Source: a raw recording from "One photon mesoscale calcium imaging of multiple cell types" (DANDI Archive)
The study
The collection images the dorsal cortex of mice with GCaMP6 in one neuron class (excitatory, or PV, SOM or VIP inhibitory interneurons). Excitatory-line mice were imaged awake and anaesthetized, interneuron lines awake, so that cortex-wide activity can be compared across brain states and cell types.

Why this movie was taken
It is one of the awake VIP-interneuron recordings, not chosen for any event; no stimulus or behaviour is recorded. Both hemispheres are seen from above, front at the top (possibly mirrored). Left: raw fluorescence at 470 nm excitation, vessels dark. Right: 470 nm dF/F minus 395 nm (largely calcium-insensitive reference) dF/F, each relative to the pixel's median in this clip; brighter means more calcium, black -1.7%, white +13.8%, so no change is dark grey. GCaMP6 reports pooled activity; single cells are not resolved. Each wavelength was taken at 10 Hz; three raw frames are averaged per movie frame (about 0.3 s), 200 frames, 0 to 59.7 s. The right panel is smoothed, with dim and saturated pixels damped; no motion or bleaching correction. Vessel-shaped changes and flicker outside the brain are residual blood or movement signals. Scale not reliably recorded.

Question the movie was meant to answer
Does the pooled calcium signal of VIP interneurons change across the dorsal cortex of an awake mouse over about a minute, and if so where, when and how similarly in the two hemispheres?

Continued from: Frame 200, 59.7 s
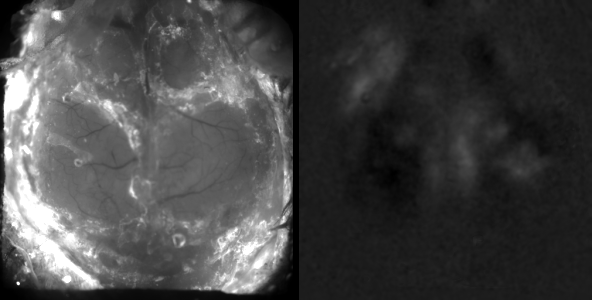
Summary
VIP interneurons mainly inhibit SOM cells, and so can release pyramidal cells from inhibition; in other work, arousal, movement and long-range input recruit them (PMC5030095). Here their pooled calcium moved among regional, often mirrored states. Paired patches, probably somatosensory, rose at 1.5 s, and posterior patches at 3.9 s. Frontolateral bands, possibly motor, rose at 6.0 to 7.2 s, and frontal and more posterior areas rose together at 20.7 to 21.0 s. By 23.4 s both frontal areas were deeply below median.

The largest event began at 26.4 to 27.0 s and spread through most of the clear cortex behind the frontal areas. Its medial core peaked near 30.3 s, frontal and far lateral parts near 31.8 s, and it fell steeply by 34.2 s. Displacement edges appear only in this event, which suggests accompanying movement, so sensory feedback, motor-related input and arousal are plausible drives. Mirrored low zones followed, ringed by activity at 37.8 to 38.7 s and deep around 44 s. A brief lateral and medial frontal volley at 48.6 to 48.9 s interrupted them. Low states then prevailed, deepest and widest at 54.3 to 55.5 s, until activity rose unevenly by 59.7 s.

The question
Yes: VIP calcium changes repeatedly, and the movie answers this partly. When and roughly where are clear: the strongest change spans about 27 to 34 s (29.7 s frame), with smaller frontal, central, lateral and posterior events throughout. The hemispheres are often similar in place and timing: mirrored points correlate at about 0.94 over the minute and still at about 0.77 outside the large event, against none when one side is shifted in time. Strength and detail differ, most plainly at 59.7 s. Area names and causes remain guesses. Movement matters mainly at 27 to 31 s. There the 395 nm reference also falls by about 3 to 5% in somatosensory cortex, so the displayed peak may overstate calcium; its 470 nm part alone is roughly half to three quarters as high. The brightest and darkest sites reach the display limits, and bright tissue and damping may trim the patches. One minute from one mouse cannot establish how typical this is.

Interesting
1. Frontal and somatosensory VIP cells uncouple in both directions: somatosensory activity outlasted frontal near 22 s, whereas frontal stepped up at 31.2 s and peaked as the somatosensory signal fell. Outside the large event the two were nearly uncorrelated within a hemisphere, while the two frontal areas moved together. This could reflect separate motor and sensory drives. I am fairly confident in the pattern, less in its cause. Whisker, limb and pupil video, with regional correlations over longer recordings, would test it.

2. Paired somatosensory low zones sat inside a ring of activity at 38.7 s and deepened by 44.1 s. SOM cells inhibit VIP cells in other work (PMC7591255), so SOM inhibition or lost input could produce this. Residual blood signal remains possible at 38.7 s, but at 44.1 s the 470 nm signal is low while the reference is close to its median, so my confidence in a neural cause is moderate to good. Paired SOM and VIP imaging, SOM silencing and independent haemodynamic measurement would separate these.

3. Hotspots kept their places while changing relative strength at 29.4 to 29.7 s, perhaps as different body representations gained input. Confidence is moderate, because movement rose at the same time. Somatotopic mapping by limb and whisker stimulation, plus two-photon imaging of single VIP cells, would test it.

